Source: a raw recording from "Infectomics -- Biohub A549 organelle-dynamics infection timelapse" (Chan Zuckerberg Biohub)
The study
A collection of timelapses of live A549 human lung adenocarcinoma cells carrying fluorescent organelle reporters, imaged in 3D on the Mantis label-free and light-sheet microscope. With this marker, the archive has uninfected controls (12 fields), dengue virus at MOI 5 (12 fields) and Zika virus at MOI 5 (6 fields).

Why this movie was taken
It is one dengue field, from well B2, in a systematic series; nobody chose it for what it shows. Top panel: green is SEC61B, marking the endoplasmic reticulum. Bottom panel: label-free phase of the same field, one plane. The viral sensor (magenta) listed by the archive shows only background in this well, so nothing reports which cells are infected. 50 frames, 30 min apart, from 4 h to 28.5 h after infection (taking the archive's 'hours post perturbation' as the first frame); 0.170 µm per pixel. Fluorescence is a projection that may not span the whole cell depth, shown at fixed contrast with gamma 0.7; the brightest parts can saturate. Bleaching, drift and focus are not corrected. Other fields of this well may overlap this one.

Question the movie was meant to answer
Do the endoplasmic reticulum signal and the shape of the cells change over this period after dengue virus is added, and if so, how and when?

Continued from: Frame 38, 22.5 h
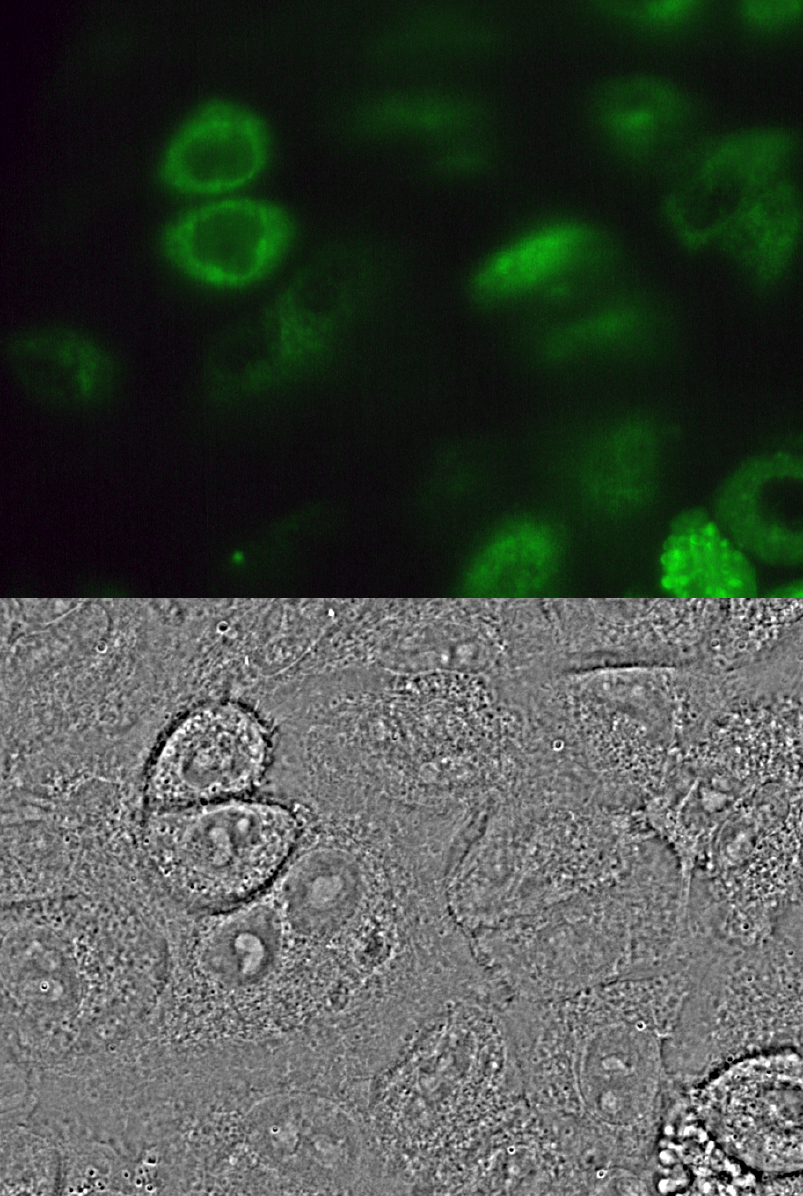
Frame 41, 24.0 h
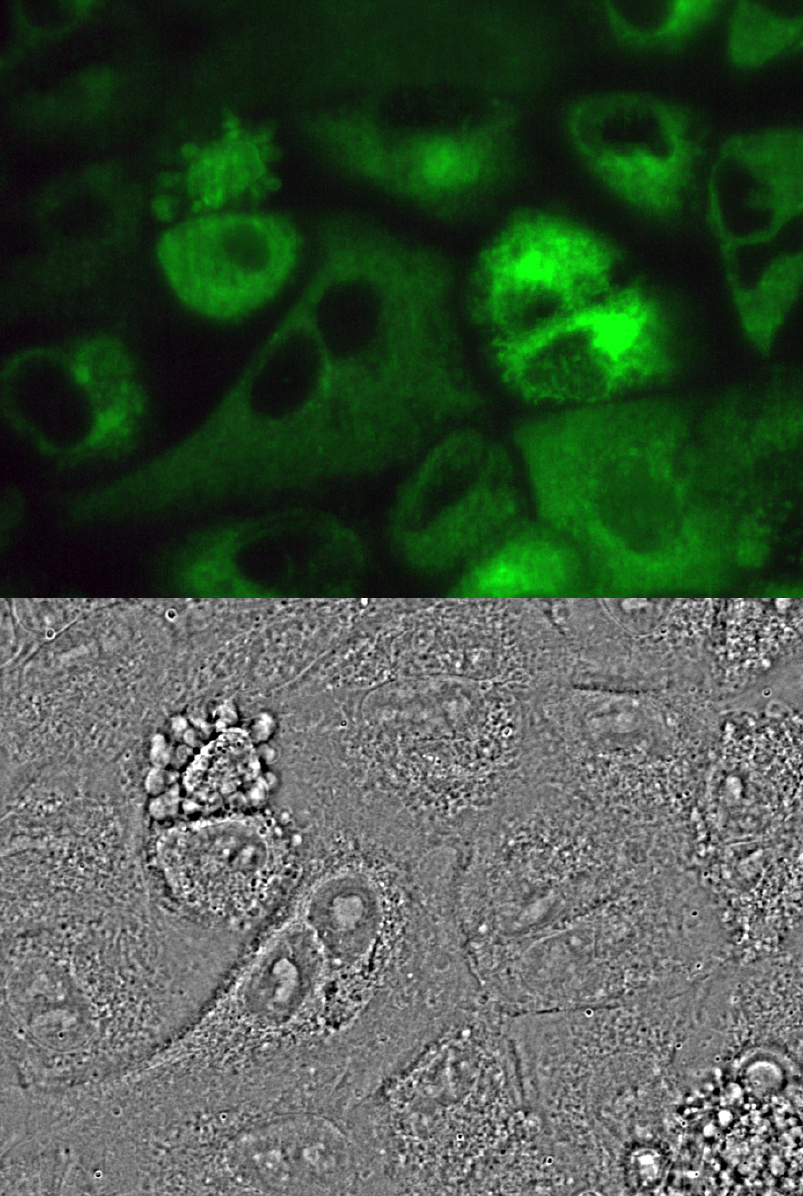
Two more cells appear to be dying by apoptosis. The compact pair's upper cell keeps its ER-rimmed nucleus through 23.5 h, then by 24 h breaks into a knotted core ringed by blebs, some containing SEC61B. In apoptosis elsewhere, caspase-activated actomyosin contraction drives such rapid blebbing. Its scalloping at 21.5 h may have been an early warning, but its recovery leaves that uncertain. Its sister keeps its nucleus and nucleoli and loses its steep edge, so it is spreading a little rather than dying.

At lower right, the large round cell loses its nuclear outline by 23 h and becomes a blebbed, vesicle-filled mass within the next half hour, so it follows its small neighbour. Clustered deaths a day after infection could reflect dengue, but infection is unmarked.

Flat cells regain SEC61B across the field, supporting depth shift over ER loss. The binucleate cell elongates along a taut, tapered edge, and the brightest pair retains its dense juxtanuclear ER.

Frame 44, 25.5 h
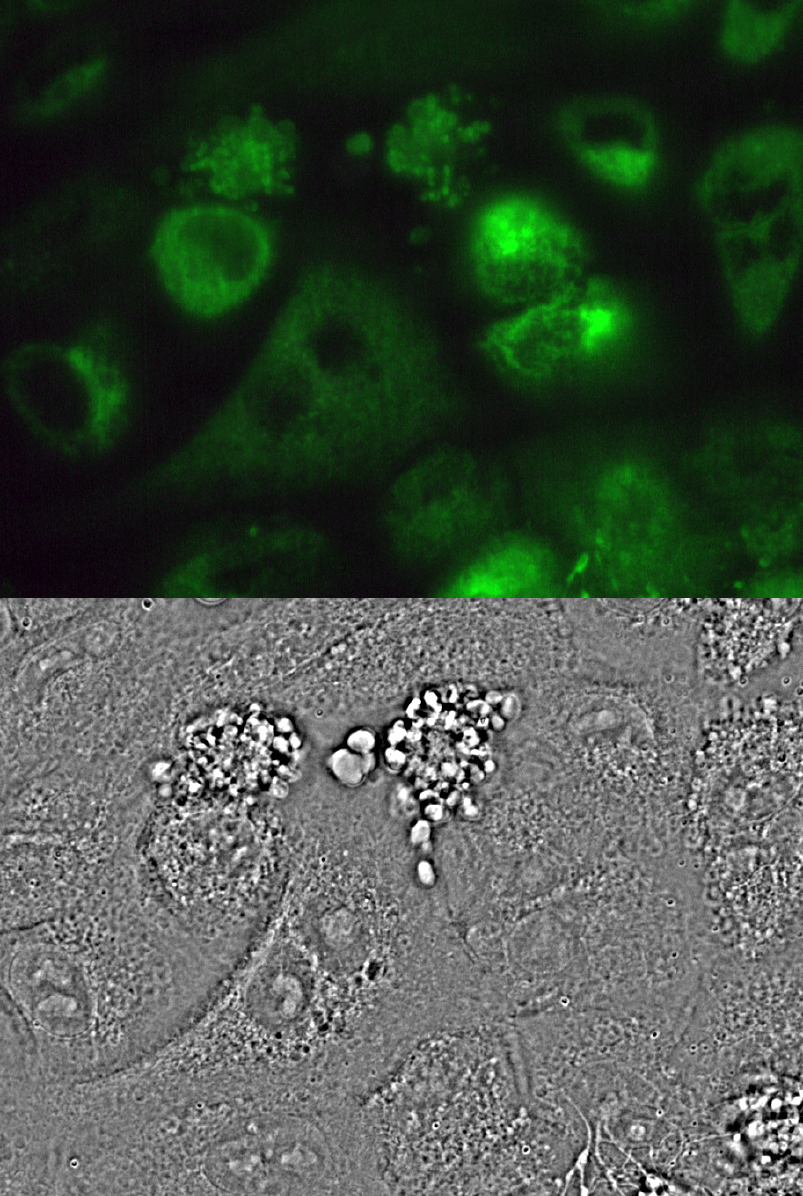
A fourth cell appears to be dying by apoptosis, and it collapses fast. The granular cell above the brightest pair is still spread at 24.5 h, with a visible nucleus and nucleoli. By 25 h it has shrunk to a blebbing body with SEC61B in its core and blebs, leaving fine retraction fibres on the substrate. By 25.5 h it is a knobbly cluster with separate-looking blebs and a beaded tail. The compact pair's dead cell likewise breaks into smaller knobs, while its sister keeps an ER-rimmed nucleus and nucleoli. More deaths late in infection could reflect dengue, but apoptosis also occurs without it and infection remains unmarked.

At the lower edge, branched, SEC61B-containing processes appear at 25.5 h, perhaps from a retracting or dying cell.

The brightest upper daughter shows one smooth nuclear profile at 24.5–25 h, favouring a connected, lobed nucleus over fragments. ER mesh then veils it as flat cells dim, again consistent with rising sampled depth. The pair's dense juxtanuclear ER persists, with no clear dengue-specific remodelling.

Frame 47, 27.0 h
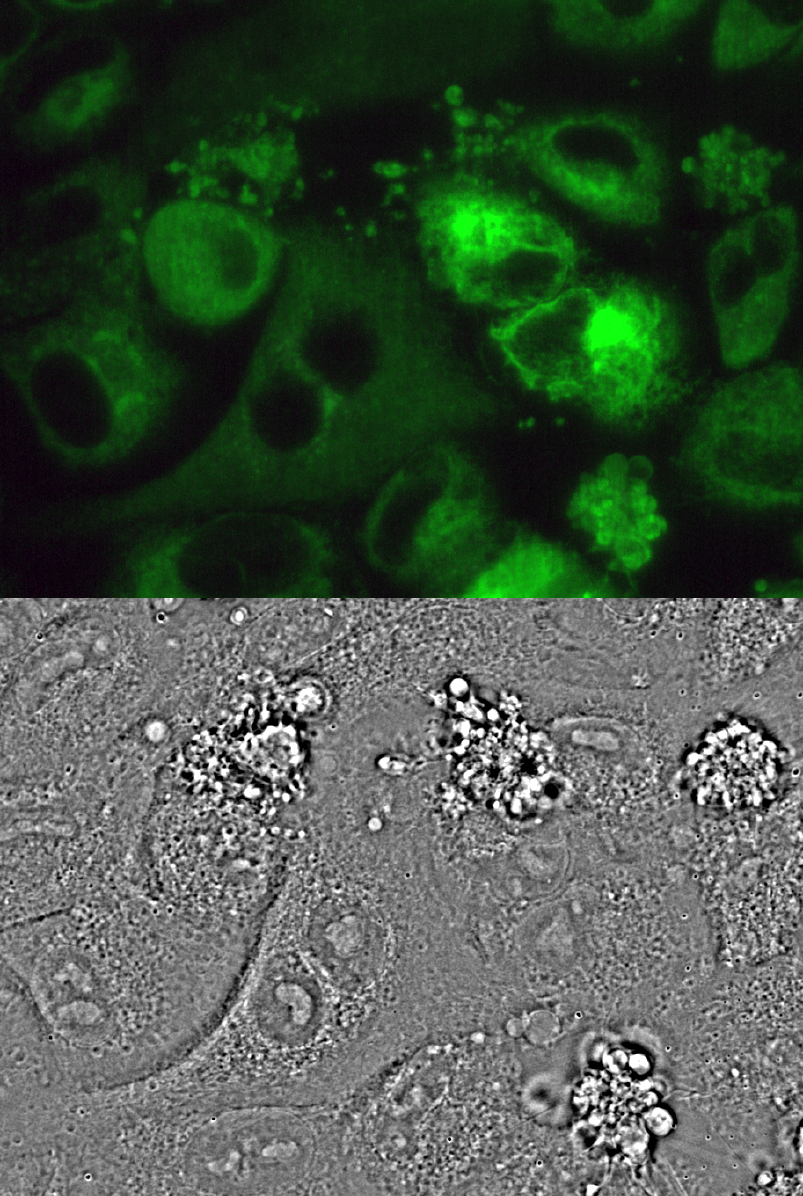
Apoptosis-like death spreads to at least two more cells. At lower right, a spread cell retains diffuse SEC61B and a nucleolus at 26 h, but by 26.5 h its place is bare substrate, with a blebbing body at the edge below; by 27 h that body is a cluster of ER-filled knobs, so the cell has most likely collapsed into it. The branched processes crossed this cell while it was still spread, so they probably came from another retracting or dying cell just outside the field. At the right edge, one of two abutting granular cells still has an ER-rimmed nucleus at 26 h and is a ball of blebs by 26.5 h, while its partner, with two nuclear compartments, survives.

The older corpses shed SEC61B-containing fragments, probably as blebs detach. Late clustering of deaths could reflect dengue, but infection is unmarked, and stress or ordinary apoptosis remains possible for any one cell.

In survivors, nuclei clear as SEC61B returns field-wide, again favouring sampled depth. The return is partial, though: the field's median signal reaches only about 60% of its 19 h level, partly because dead and retracting cells leave gaps. The brightest pair keeps fine peripheral tubules. The lower daughter's saturated juxtanuclear ER looks larger, but inherited asymmetry and depth could explain this without viral clustering.

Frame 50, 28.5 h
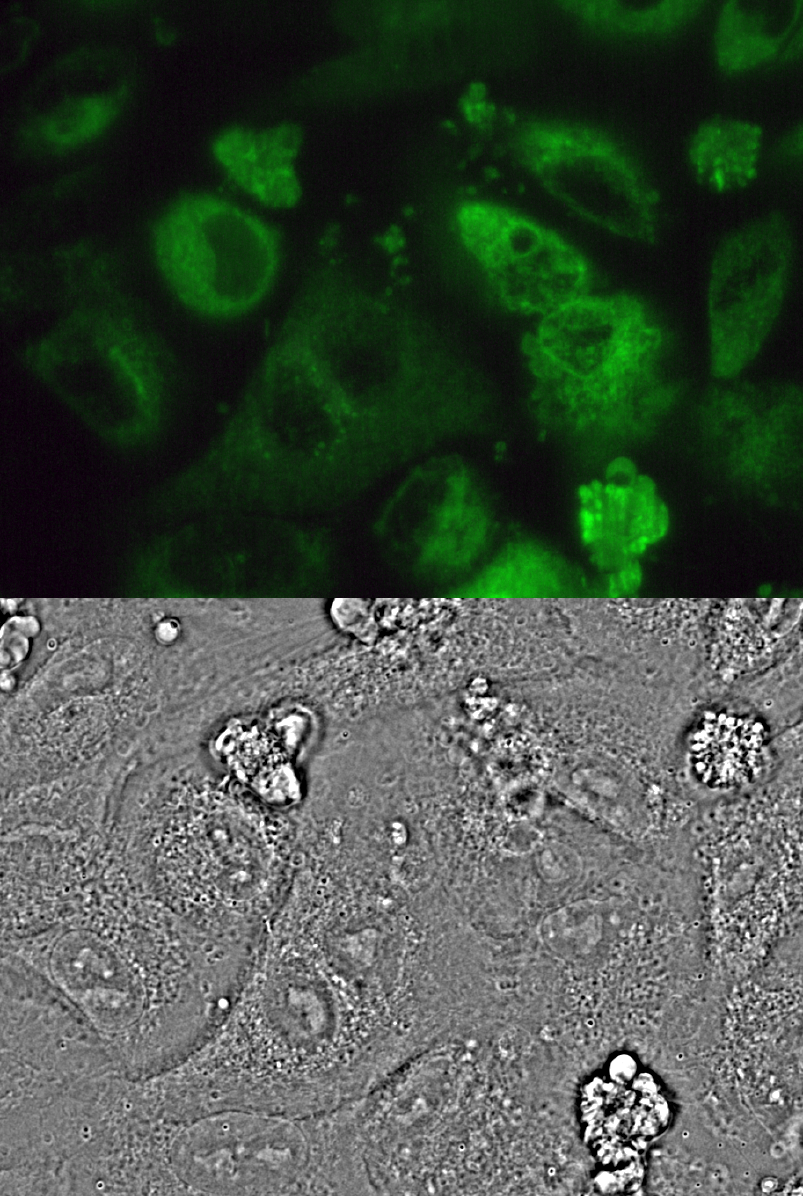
The surviving cells still keep an organised ER, while the dead cells break down in different ways. The compact pair's corpse condenses from loose blebs into a three-lobed body by 28.5 h. The granular cell's remains lose much of their phase contrast and SEC61B, probably by dispersing, detaching or being cleared by neighbours. Refractile bodies also appear at the upper and left edges, either newly dead cells or drifting corpses.

The brightest lower daughter's dense juxtanuclear ER shrinks stepwise and is no longer distinct at 28.5 h, arguing against a fixed viral membrane cluster; dispersal is possible, and depth probably contributes. Its sister shows a small ER-rimmed compartment, a nuclear lobe, micronucleus or vacuole. Both remain flat in phase.

Cell shape changed through early mitoses and then deaths from about 22 h. Survivors' ER kept its layout, but the field's median SEC61B is now about 43% of its 19 h level. Two other dengue fields of this well fall similarly, while three uninfected fields stay at 80–100%, so bleaching does not explain it; gaps left by lost cells explain part. Those controls also show no lasting blebbed corpses, which ties the deaths to the infected well, although infection of each dying cell remains unmarked.

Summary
A549 cells carry a continuous ER, here marked by SEC61B, that wraps the nucleus and reaches outward as tubules; from other work, dengue replicates on this membrane. From 4 h the sheet was mobile and cycling. Five divisions were confirmed between about 7 and 13 h, each sharing the ER between daughters and re-forming ER-rimmed nuclei; edge cells probably divided too, one as late as 17.5–18 h. Most daughters flattened within about an hour, but the left-of-centre pair stayed compact for some 16 h. Between 13 and 21 h cells mainly moved and reshaped and kept an organised ER, with lasting dense ER beside the nucleus in the brightest pair and in a few other cells. From about 22 h, at least six cells shrank and blebbed in an apoptosis-like way, with SEC61B carried into the blebs, while neighbours stayed spread with visible nuclei. SEC61B dipped at 7, 17 and 22.5 h; uninfected fields dipped at the same times, so these swings are imaging depth, not infection. After 24 h the signal failed to recover fully here, unlike in the controls.

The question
Mostly yes for shape, partly for the ER. Cells rounded and divided at 6.5–18 h, then died by blebbing from 22 h, plainest at 24, 25, 26.5 and 28.5 h. Two other dengue fields of this well also filled with blebbed corpses, the first at about 17.5–18 h, while three uninfected fields kept none. The ER changed strongly within dividing and dying cells, but survivors showed no lasting, field-wide change in its layout. Median SEC61B at 28.5 h was 37–43% of its 19 h level in the three dengue fields and 80–100% in the controls. Bleaching therefore does not explain the late fall. Lost and retracting cells explain part of it; weaker signal in survivors is possible, since dengue represses host translation in A549 cells in other work (PMC5225315). A small difference in sampled depth between wells is not excluded. The deaths and dimming go with the infected well, but only one dengue and one control well were compared and no marker shows which cells were infected. Small replication pockets would be unresolvable here. Replicate wells and viral antigen staining are needed.

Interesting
1. *Sister cells with opposite fates.* The compact pair failed to spread after its division at 7 h; one sister blebbed at 24 h while the other survived, softening its edge but staying taller than its neighbours. Weak adhesion, mitotic damage or unequal infection could explain this. A compact pair in another dengue field survived to the end, so staying compact does not by itself mean death. Track many sister pairs in control and infected wells, then stain for dengue NS3 or E protein and cleaved caspase-3.

2. *Prolonged rounding before death.* A cell at the lower-right edge rounded at about 16 h, was not seen to divide, and a rounded cell there blebbed at 22 h, whereas other mitoses took an hour or less. Failed mitosis is one reading, but the cell partly left the field. Division itself did not stop: edge cells divided here at about 18 h, and cells in the other dengue fields divided at about 17 and 21 h. Image a wider area with a chromosome marker and time mitosis in both conditions.

3. *Lasting dense ER beside nuclei.* Both brightest daughters kept this ER for hours, as inherited membrane or centrosomal clustering would; the far-left cell formed separate bright foci at 12.5–13.5 h that then joined. Flaviviruses gather ER into perinuclear replication compartments in other work (PMC10754076), but uninfected fields here also contain cells with dense juxtanuclear ER. Measure cluster area and growth in both conditions, stain dsRNA and centrosomes, and use electron microscopy.

